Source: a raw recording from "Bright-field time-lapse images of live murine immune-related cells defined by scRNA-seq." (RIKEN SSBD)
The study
The depositors filmed single live mouse cells in bright field, isolated each with an automated cell picker, and profiled it by single-cell RNA sequencing, which gave its type. One set covers three cell lines (T cell, leukemia, hematopoietic progenitor), apparently imaged as a mixture (inferred from the file name); the other covers primary blood CD4+ T, CD8+ T and B cells.

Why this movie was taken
It is one of many recordings pairing a cell's appearance over time with its sequenced type; it was not chosen for any event. This cell was assigned to the T cell line. No treatment, stimulus or control is recorded; medium, temperature and substrate are unknown. Greyscale transmitted light, one focal plane, Nikon Ti2-E, 20x objective; brightness is optical contrast that depends on focus, not a reporter. 30 frames, 1 min apart, 0 to 29 min. The field is a 32 x 32 µm crop, enlarged 4x from 100 x 100 pixels (0.08 µm per pixel as shown), so fine detail is limited. The crop appears to be re-centred on the cell in each frame (inferred), so travel cannot be read, and neighbours or debris may shift with it.

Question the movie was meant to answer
What do the outline, surface and internal texture of a cell of this type look like, and do they change over about half an hour?

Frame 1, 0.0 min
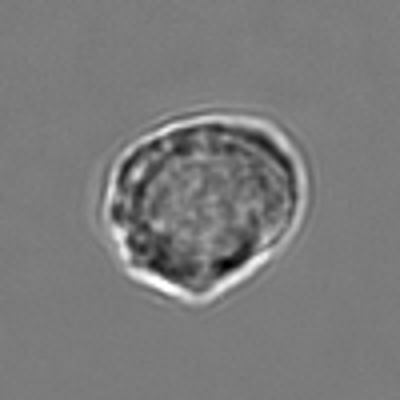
This is a single cell from a mouse T cell line, living and unlabelled, so contrast comes from refractive-index differences between membrane, cytoplasm, organelles and nucleus. Its shape reflects a balance: cortical actin and myosin, tethered to the plasma membrane, pull the cell toward a sphere, while local actin polymerisation or cortical weakening can push out ruffles, blebs or a leading edge. In other T cells, that balance shifts within minutes during crawling or activation. Here no stimulus is recorded, so the movie probes the cell's baseline behaviour over half an hour, to be set beside its transcriptome.

At the start the cell appears intact and is about 15 µm across, large compared with a resting blood lymphocyte and in keeping with a growing cell line. A broad, finely mottled centre bounded by a curved edge is probably the nucleus; with no visible condensed chromosomes or cleavage furrow, interphase is likely. The cytoplasm forms a thin rim, widening along one flank where small granules or vesicles crowd together. Most of the surface is smooth, but one side draws out to a blunt corner between two straightened edges. The cortex is therefore not uniformly rounded: this could be a small protrusion, a point of adhesion or early polarity, and one frame cannot separate these.

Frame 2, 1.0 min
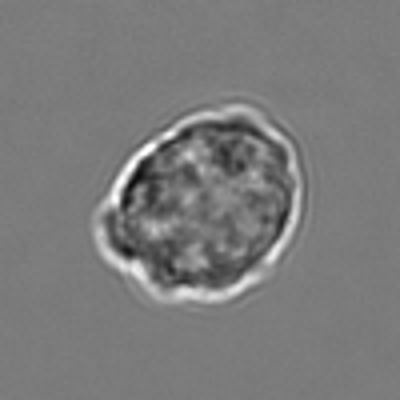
The cell is remodelling its cortex within a minute, so the blunt corner was not a fixed feature. That corner has flattened into a gently scalloped edge. The granule-rich flank now carries a rounded lobe about 5 µm wide, set off by a notch on either side, and a smaller bump has risen on roughly the opposite side. Protrusions at separate sites, with little change in overall size, suggest local shifts in cortical strength rather than swelling or one committed leading edge.

The lobe could be a bleb, where pressure pushes out membrane over a weakened or detached cortex, or a ruffle driven by actin polymerisation. Its smooth outline fits a bleb, but dark material inside it shows that it is not simply clear fluid, and 1 min sampling misses how it grew.

The interior is now coarser and the probable nuclear edge is harder to trace. Organelles may have moved over the nucleus, but cell rotation or a focus shift could look the same.

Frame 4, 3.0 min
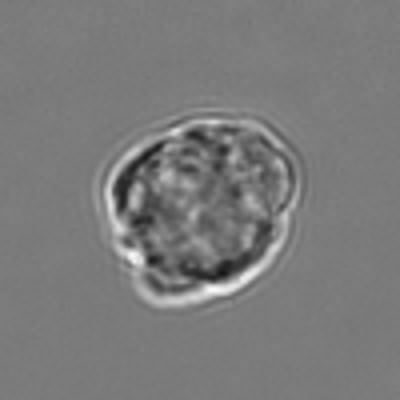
The cell is cycling its protrusions: each is withdrawn or absorbed within about a minute while others form elsewhere, with no lasting front. By 2 min the granule-side lobe had merged into a smooth contour and the small opposite bump had given way to a broad dome, about 11 µm across. By 3 min that dome had flattened along the top, leaving a rounded shoulder ending in a sharp notch, and a new lobe about 5 µm wide had emerged near the first one's site.

This turnover fits blebbing but does not prove it, because ruffles can also be brief. In blebbing cytotoxic T cells, blebs grow in about 19 s and retract in about 32 s (PMC7028084), so frames a minute apart rarely follow one bleb. In the new lobe a thin line runs across the base, with coarse dark material mostly behind it, as expected if membrane lifted off an older cortex that still holds organelles back. In other cells, actin and myosin then rebuild beneath the bleb and pull it in. Cell rolling could also bring bumps in and out of the focal plane. Overall size is nearly unchanged, which argues against swelling.

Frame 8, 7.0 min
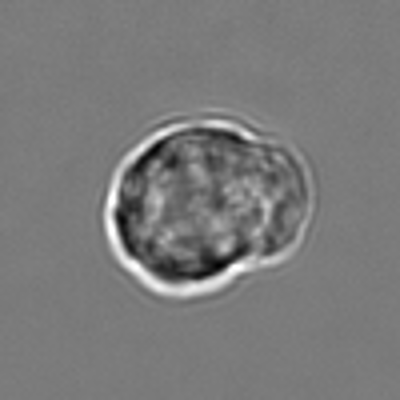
The cell now pushes cytoplasm out mainly on one side, opposite the granule-rich flank, so the earlier "no lasting front" needs softening: the dome, shoulder and present cap all arose there, though none persisted unchanged. By 4 min the granule-side lobe had gone and the favoured side came to a point. The cell was rounder at 5 min, cornered again at 6 min, and by 7 min had formed a cap about 10 µm wide, pinched at both edges.

A weaker cortex there, beside a contractile ring or band, could explain this shape. Mottled material fills the cap, so it is more than a clear new bleb. The granule side was active too: its membrane was ragged at 5 min, and at 6 min a thin layer up to about 2 µm deep stood outside a pale inner edge along that flank, possibly membrane lifted off the cortex or an overlapping fold. By 7 min the layer had gone and the flank was smooth, perhaps drawn taut as the cap filled. This suggests weak polarity at most, although crawling cannot be judged and rolling remains possible. A curved boundary at 4 min supports an intact, interphase nucleus.

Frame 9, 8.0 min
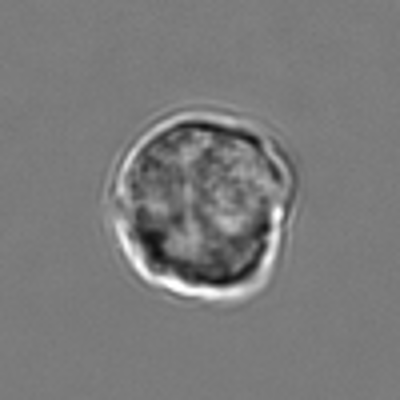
The cell has rounded up again, so the cap and its narrow waist lasted no longer than the earlier protrusions. Its long axis shortened from about 16.5 to 14 µm while the cross-axis grew slightly to about 15 µm, which fits cytoplasm being redistributed within the cell rather than lost. Cortex rebuilt under the cap may have pulled it in, or the proposed contractile band may have relaxed and let cap and body merge. Rolling that turned the cap toward or away from the viewer could give the same outline.

A shallow bulge about 6 µm wide remains on the former cap side, either its remnant or a new bleb. Beyond it, the rim changes abruptly in contrast at two nearly opposite points, so the two halves probably slope differently or sit at different heights. A dark band lines one flank just inside the brightest stretch of rim, so it may be partly edge contrast rather than gathered organelles. A pale line crosses the interior, possibly a nuclear fold. The whole interior pattern has changed, so rolling now deserves more weight and the weak polarity less.

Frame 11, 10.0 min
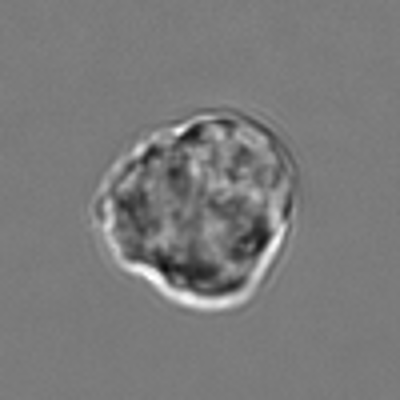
The cell has left its brief rounded state and is pushing out on two sides at once, so one-sided polarity looks weaker still. By 9 min a lobe about 6 µm wide had risen opposite the remaining bulge, which had itself broadened into a shoulder. Ragged membrane beside the lobe may be wrinkled, contracting cortex. By 10 min the lobe had spread into a broad, mottled bulge between two notches, and the ragged patch had smoothed. Cytoplasm was probably driven into locally weakened cortex, pulling folded membrane taut.

At 9 min a thin curved line set off a rounded, fine-textured nucleus from a dark crescent of probable organelles. The pale line seen at 8 min lay in nearly the same place inside it, supporting a nuclear fold or lobe. This weakens my case for rolling: the surface changed while that landmark stayed put, so much of the change is probably real cortical remodelling. At 10 min the nuclear edge blurs, through deformation, overlying organelles or focus.

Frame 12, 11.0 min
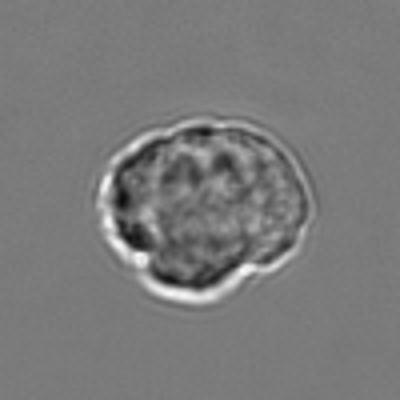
The cell is tightening its cortex around one bulge while cytoplasm shifts sideways, so it is now lobed rather than evenly rounded. The existing notch beside that bulge has sharpened, and the straight edge on its other flank has folded into a new cleft, leaving a lobe about 8.5 µm wide. A second, broader lobe has swelled just beyond the new cleft. The cell lengthened from about 16 to 17 µm this way and narrowed from 16 to 15 µm across, which suggests redistribution rather than volume gain. Actomyosin probably gathered at the clefts, although cortex bulging out on either side of a fixed point would look similar. The clefts flank one lobe rather than bisecting the cell, so this is not a cleavage furrow.

Dark material, probably organelles, now lines one end and the lobe, outside a finer-textured centre that is probably the nucleus. Two dark patches there could be nucleoli or overlying organelles. The pale fold is no longer traceable, so rotation or a focal shift again remains possible.

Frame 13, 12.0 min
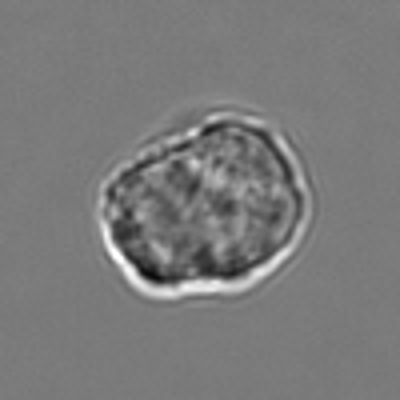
The cell has released both clefts within a minute and is contracting elsewhere. The lobe has merged into the body: membrane at the old clefts moved outward, while the lobe's crest sank into a shallow dent. The clefts' rapid loss supports transient cortical constriction rather than division.

On the opposite side, one flank has straightened over about 9 µm and its membrane looks beaded. It ends in a step, beyond which a smooth, finely textured bulge about 11 µm wide rises. Probably actomyosin is shortening and wrinkling the cortex along the straight flank, pushing cytoplasm into softer cortex beside it. Length fell slightly and width barely changed, which again suggests redistribution rather than swelling. Rolling could still have swapped which surfaces lie in profile.

The central dark patches no longer keep their spacing: one is near its old place, while the other has apparently moved deeper or been replaced. This makes overlying organelles somewhat likelier than two fixed nucleoli, although nuclear deformation or a focal shift could do the same.

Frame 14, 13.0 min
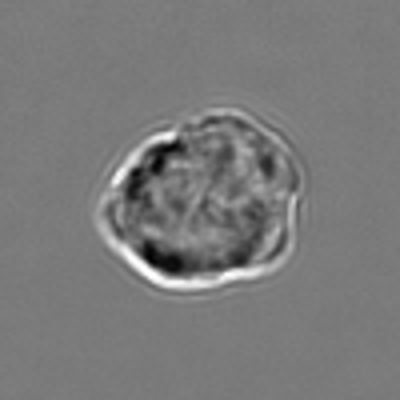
The cell is now probably lifting small blebs at two corners while the contracted flank relaxes. On the side opposite that flank, a pale crescent about 6 µm long separates the outer membrane from a thin inner curve, and a smaller one has appeared at the tapered end. Coarse dark material stays behind these curves. As with the thin layer at 6 min, this fits membrane lifting off a cortex that holds organelles back, although overlapping folds could look similar.

The straight, beaded flank has bowed outward and become smooth, probably as contraction eased and cytoplasm pulled wrinkled membrane taut. Dense dark clumps, probably organelles, now line it, though its altered rim contrast means tilt or focus could exaggerate them. The 11 µm bulge persists but now ends in a notch beside the larger crescent. Overall size shrank only slightly, so swelling is unlikely.

A pale diagonal line crosses the finer-textured centre again, perhaps the nuclear fold seen earlier, which would fit an intact interphase nucleus.

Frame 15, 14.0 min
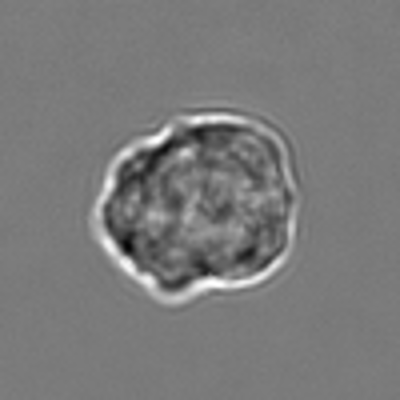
The cell has lost both crescents within a minute, which fits short-lived blebs. The membrane over the larger one barely moved inward, and mottled cytoplasm now reaches closer to it. The old cortex beneath may have come apart and let the contents flow in. However, blebs in other T cells can grow and retract in under a minute (PMC7028084), so a first bleb could also have been hauled back and replaced unseen, or a fold could have left focus.

The cell has also pushed out a new knob about 3.5 µm wide, close to where a dense clump lay at 13 min. It has a beaded edge on one side and a shallow dent on the other, as expected if contracting cortex forced cytoplasm through a weak spot. The flank that had relaxed is scalloped again, with a deeper notch at its old step, so contraction has probably returned there.

Most dark clumps have faded while the rim has become more even, so tilt or focus may have exaggerated them earlier. A shorter pale streak remains near the possible nuclear fold, giving modest evidence against wholesale rolling.

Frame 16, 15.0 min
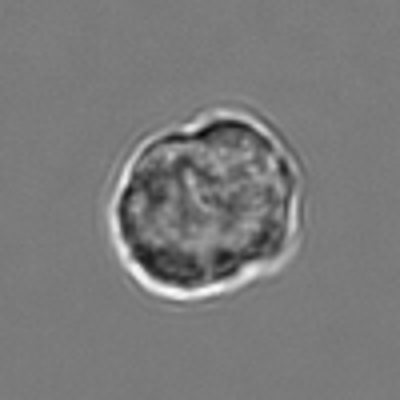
The cell is rounding up again and reabsorbing its newest protrusion, while one indentation persists. The knob has merged into a smooth arc, its dented neighbour has filled out and the tapered end has drawn in, so length has fallen from about 16 to 15 µm. Rebuilt cortex probably evened out tension there. The scalloped flank has smoothed too, but its notch remains, shallower, beside the broad bulge, so constriction there probably relaxed only partly.

A small pale pocket, about 3 µm wide, now lies outside a dark inner edge at one corner. It is probably a fresh bleb, though a thin fold would look similar.

Dark material, probably organelles, now forms an interrupted crescent beneath the smooth arc, outside the finer-textured probable nucleus. The pale central line is sharper but slants the other way, so the nucleus may have turned or refolded. This weakens my use of the 14 min streak as evidence against rolling.

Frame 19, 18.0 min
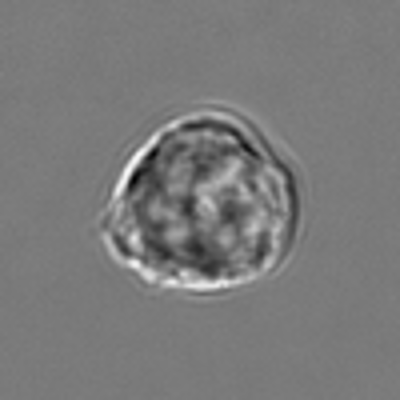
The cell has passed through a brief smooth state and is now contracting along one flank while its membrane probably lifts on the far side. By 16 min the lingering notch and the pale pocket had both gone, so that constriction was transient too. The outline was then a smooth oval, about 15.5 by 13 µm, with one small bump, so tension had evened out without fully rounding the cell. By 17 min the cortex had become angular, with a straight flank about 9 µm long between two corners. Now one corner is drawn to a point, the other has been pulled in, and the membrane between them is beaded, probably wrinkled by shortening actomyosin.

Opposite, a thin, pale layer about 9 µm long lies outside fine inner curves. Pressure from the contracting flank could have raised a shallow bleb there, though a thin ruffle, or tilt altering the rim's contrast, could look similar. Overall size barely changes, so swelling remains unlikely.

Apart from the rounder spell at 8 to 10 min, the long axis has mostly kept one orientation since the start. That suggests some lasting asymmetry or anchorage without a lasting front, and argues against free spinning. The interior has become coarsely blotchy and the central line could not be followed through 17 min, so today's pale diagonal band cannot be matched to the nuclear fold.

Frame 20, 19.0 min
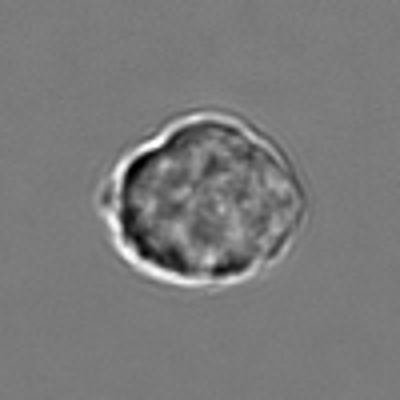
The contracted flank has relaxed, and the cell is now probably pinching its cortex on the opposite side. The beaded membrane has become smooth and gently bowed, as expected if contraction eased and its wrinkles were drawn taut. A new notch has folded into the previously straight upper edge, and with a shallower dent it frames a dome about 7.5 µm wide. The cell also lengthened slightly, to about 16 µm, while narrowing to about 14 µm across, which again suggests redistribution rather than swelling.

The far side has lost most of the thin curves beneath its pale layer and now tapers to a blunt corner filled with mottled cytoplasm. A shallow bleb may have filled as its old cortex came apart. Near the earlier drawn-out point, a small cap about 3 µm wide lies outside the main rim, either a remnant of that point or a new bleb.

Dense dark material, probably organelles, lines the relaxed flank, although tilt or focus could exaggerate it. The pale diagonal band has gone, so it was not a stable nuclear landmark.

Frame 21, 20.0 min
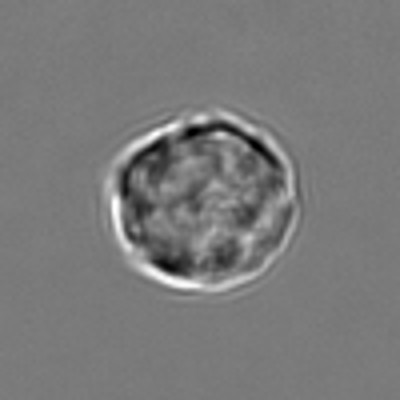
The cell is rounding up again, as at 5 and 8 min, so a near-circle is a shape it returns to between some bouts of local contraction. The notch and dent framing the dome have opened out, the blunt corner opposite has drawn in, and the small cap has merged into the rim or left focus. Length fell from about 16 to 15 µm while width rose to about 14.5 µm, again fitting redistribution. Cortical tension has probably evened out, though not fully: short, straight facets meet at an obtuse corner where the dome stood.

A dark band about 9 µm long now lies beneath that corner, with a thin pale arc inside it. It could be a layer of cytoplasm between membrane and an older cortex, but a tilted surface or focus shift could look the same. The dense material along the relaxed flank has thinned to separate clumps, one now farther from the membrane, so it was not a fixed organelle layer. No nuclear edge can be traced with confidence.

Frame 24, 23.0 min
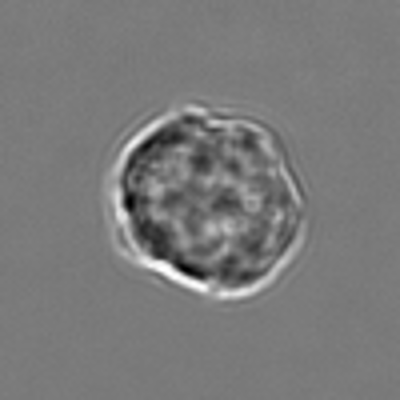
The cell has gone through another cycle: it rounded up, lifted a small bleb, lost it, and is now reshaping its cortex elsewhere. At 21 min the flank beside a small, beaded corner was straight, probably shortened by actomyosin. By 22 min the cell was nearly round and smooth, and a shallow cap about 4 µm long sat near that corner, outside an unbroken inner edge. This is one of the clearer bleb-like forms so far, as if pressure had lifted membrane off the cortex.

By 23 min the cap has gone, and a thinner pocket about 3 µm long lies farther around the same side, roughly 60° from where the cap stood. The interior texture stayed recognisable from 21 to 23 min and turned by less than about 10° per minute. The pocket is therefore more likely a new bleb than the old one carried round, and wholesale rolling is unlikely over these two minutes. Elsewhere a step has folded in, and paired thin edges meet near a corner, suggesting lifted or overlapping membrane.

The dark band I read at 20 min as possible cytoplasm appeared along much of the rim by 22 min, so surface slope or focus is likelier. Size stays near 15 µm, arguing against swelling.

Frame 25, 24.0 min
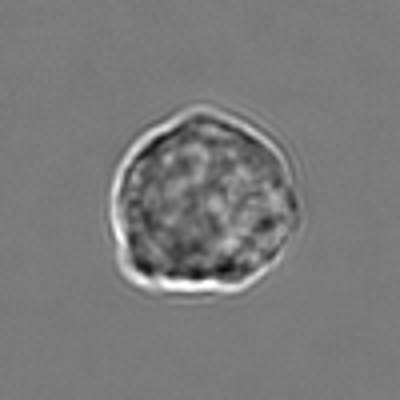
The cell has pushed out a small lobe close to its newest bleb while smoothing the cortex elsewhere. The pale pocket of 23 min and its inner edge are gone, and a blunt corner lobe about 3 µm wide, centred some 2 µm farther around the rim, now holds dark material, with a shallow notch on one side. The pocket's old cortex may have broken down and let cytoplasm in, but the shift makes a second protrusion beside the first just as likely, and rolling could have brought a different corner into profile.

Beside the lobe, the membrane runs straight for about 7 µm, backed by a row of dark clumps. The straight segment here at 23 min sloped differently, so this cortex has either re-contracted or turned slightly with the cell. The step on the opposite side has opened into a smooth, obtuse peak, and the paired edges are no longer visible, as if lifted or folded membrane had settled back.

The cell remains about 15 µm across, again favouring redistribution over swelling. A faint curve inside the rim may be nuclear edge, but is too incomplete to trust.

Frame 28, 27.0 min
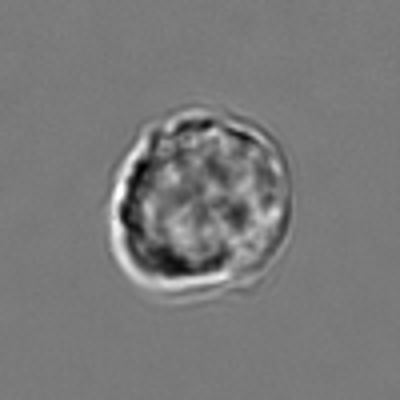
The cell has produced its most clearly bleb-like burst so far, then rounded up and begun puckering elsewhere. At 25 min two rounded lobes stood side by side, one at the former corner lobe and one just beyond it. The outer one, about 4.5 µm long, had a thin wall and a narrowed base, as expected of membrane lifted off the cortex, but its inside was no paler or emptier than the body, so cytoplasm may already have entered it. Overall length reached about 17 µm while width fell to about 13 µm, so contraction of the body probably drove fluid into weak cortex.

By 26 min both lobes had gone and the cell was near 15 µm again. On the opposite side, a pale, pointed cap about 7.5 µm long lay outside an inner edge. By 27 min it has settled into a smooth arc ending at a step, and a new notch sets off a small lobe about 4 µm wide. Rebuilt cortex could have retracted the blebs, though rolling could have hidden them.

A pale band crossed the interior at 25 min but did not persist, so a nuclear fold remains unproven. Dark material now crowds one side, perhaps organelles, though uneven rim contrast suggests tilt or focus exaggerates it.

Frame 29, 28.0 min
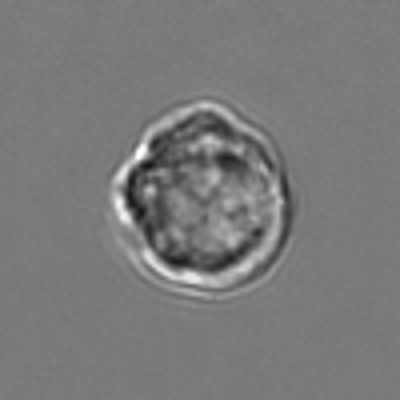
The cell has probably pushed more cytoplasm into the small lobe beside the notch, turning it into a broad, peaked dome about 8 µm wide. Mottled material fills the dome, so it is more than a clear new bleb. Its flanking notch has become shallower and now lies farther around the rim, as if the lobe's base had widened; rolling that brought a larger bulge into profile could look similar. Beyond the notch, the previously smooth flank has drawn out to a blunt corner with a beaded rim, probably where cortex is contracting and wrinkling.

Opposite the dome, the step has been smoothed into a continuous arc. A thin outer line beside it could be lifted membrane, but an optical fringe is as likely. The cell is only slightly longer, again arguing against swelling.

The dense crowd of dark material has thinned, so tilt or focus probably did exaggerate it. A dark arc now separates the dome from a finer-textured, rounded centre, perhaps organelles against the nuclear edge.

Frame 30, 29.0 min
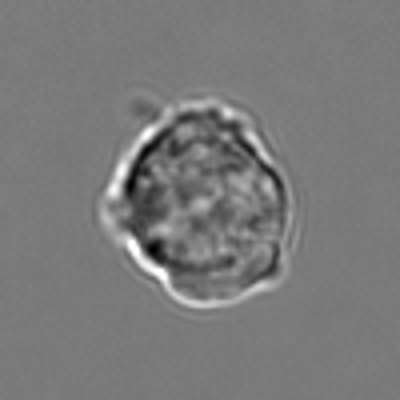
The cell ends the recording by probably lifting a new bleb opposite the dome, where the rim was a smooth arc a minute ago. Between a notch and a sharp corner, a pale, evenly textured bulge about 9 µm wide and 3 µm deep holds little coarse material. Behind it a dark band about 7 µm long probably marks organelles held back by the old cortex. The faint outer line I called as likely fringe at 28 min may therefore have been early lifted membrane, though similar fringes persist elsewhere.

The dome has lost its notch to a straight flank and its peak to a crinkled crest, while the opposite flank has dented, so contraction there may have driven fluid across the cell. Just off the crest a soft dark spot about 2 µm wide has appeared, out of focus: it could be the tip of a protrusion, a shed vesicle or passing debris. The blunt corner now carries a small pale lobe. Both axes grew by about 1 µm, largely through protrusions, but slight swelling or focus cannot be excluded. The interior pattern is partly recognisable from the previous minute, turned by about 10°, modest evidence against wholesale rolling.

Over half an hour this cell showed repeated bleb-like remodelling, without a lasting front or division. No reliable nuclear edge can be traced now.

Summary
This T cell probably alternates between more even cortical tension, which smooths or rounds it, and local actomyosin contraction, which drives cytoplasm into weaker cortex as bleb-like bulges. It began rounded with one blunt corner (0 min), lost that within a minute, and raised and lost lobes until a mottled cap formed at 7 min. It was near-round at 8 min, lobed with deep clefts at 11 min, and released the clefts at 12 min. Pale crescents at 13 min were gone by 14 min, when a knob appeared. It was a smooth oval at 16 min. Near-round shapes returned around 20, 22 and 26 min, separated by straight or beaded flanks, and a two-lobed burst came at 25 min. The cell ended with a broad, pale bulge backed by a dark band (29 min). Its axes stayed mostly between 13 and 17 µm, which fits redistribution of cytoplasm, though volume was not measured. Myosin, cortex and pressure were never imaged, and rolling could explain some changes.

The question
The movie answers partly. The outline clearly changes: a rounded body with a blunt corner (0 min), a broad bulge between notches (10 min), scallops and a knob (14 min), a near-circle with a small cap (22 min) and a pale bulge (29 min). The surface switches between smooth, notched and beaded, usually within one or two frames, without a lasting front, although the long axis mostly kept one orientation for the first 18 min. The interior is mottled. Dark bands lie mostly just inside the brightest stretches of rim, so they are partly edge contrast and not a reliable map of organelles. A probable nuclear edge shows best at 0 min but is unreliable later. Internal changes are only weakly answered: in most one-minute steps the interior pattern could not be matched to the next, through focus, rolling or real movement, though it stayed in place from 21 to 23 min while the rim changed. One cell cannot define its type.

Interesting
1. Some bulges lie outside an inner edge, as if membrane had detached from an older cortex (6, 13, 22, 29 min). Others hold mottled cytoplasm, so blebs may fill as that cortex breaks down. Blebs in other T cells grow and retract in under a minute (PMC7028084), so no single bleb was followed, and the lobe at 24 min stood about 2 µm from the pocket of 23 min. Confidence is moderate for blebbing and low for filling. Membrane and F-actin labels imaged every second or two would test it, with myosin inhibition by para-nitroblebbistatin.

2. Near-round shapes kept returning between bouts. This could be a tension cycle or irregular local failures. Confidence is high for the recurrence in outline and low for a rhythm. Longer, faster 3D recordings with a myosin reporter, across many cells, would separate these and exclude rolling.

3. Blebbing continued without fragmentation, and the outline area was only about 5% smaller in the last ten minutes than in the first ten. Other cells of this line in the dataset also raise and lose lobes, so the behaviour is not peculiar to this cell. In cytotoxic T cells, blebs were seen after Arp3 was reduced but not in controls (PMC7028084), so weak branched actin is one possible cause, beside low adhesion or handling stress; early apoptosis is not excluded. Confidence is low for any cause. Annexin V and caspase reporters, varied substrates, and Arp2/3 and stress-gene expression in the paired transcriptome would help.

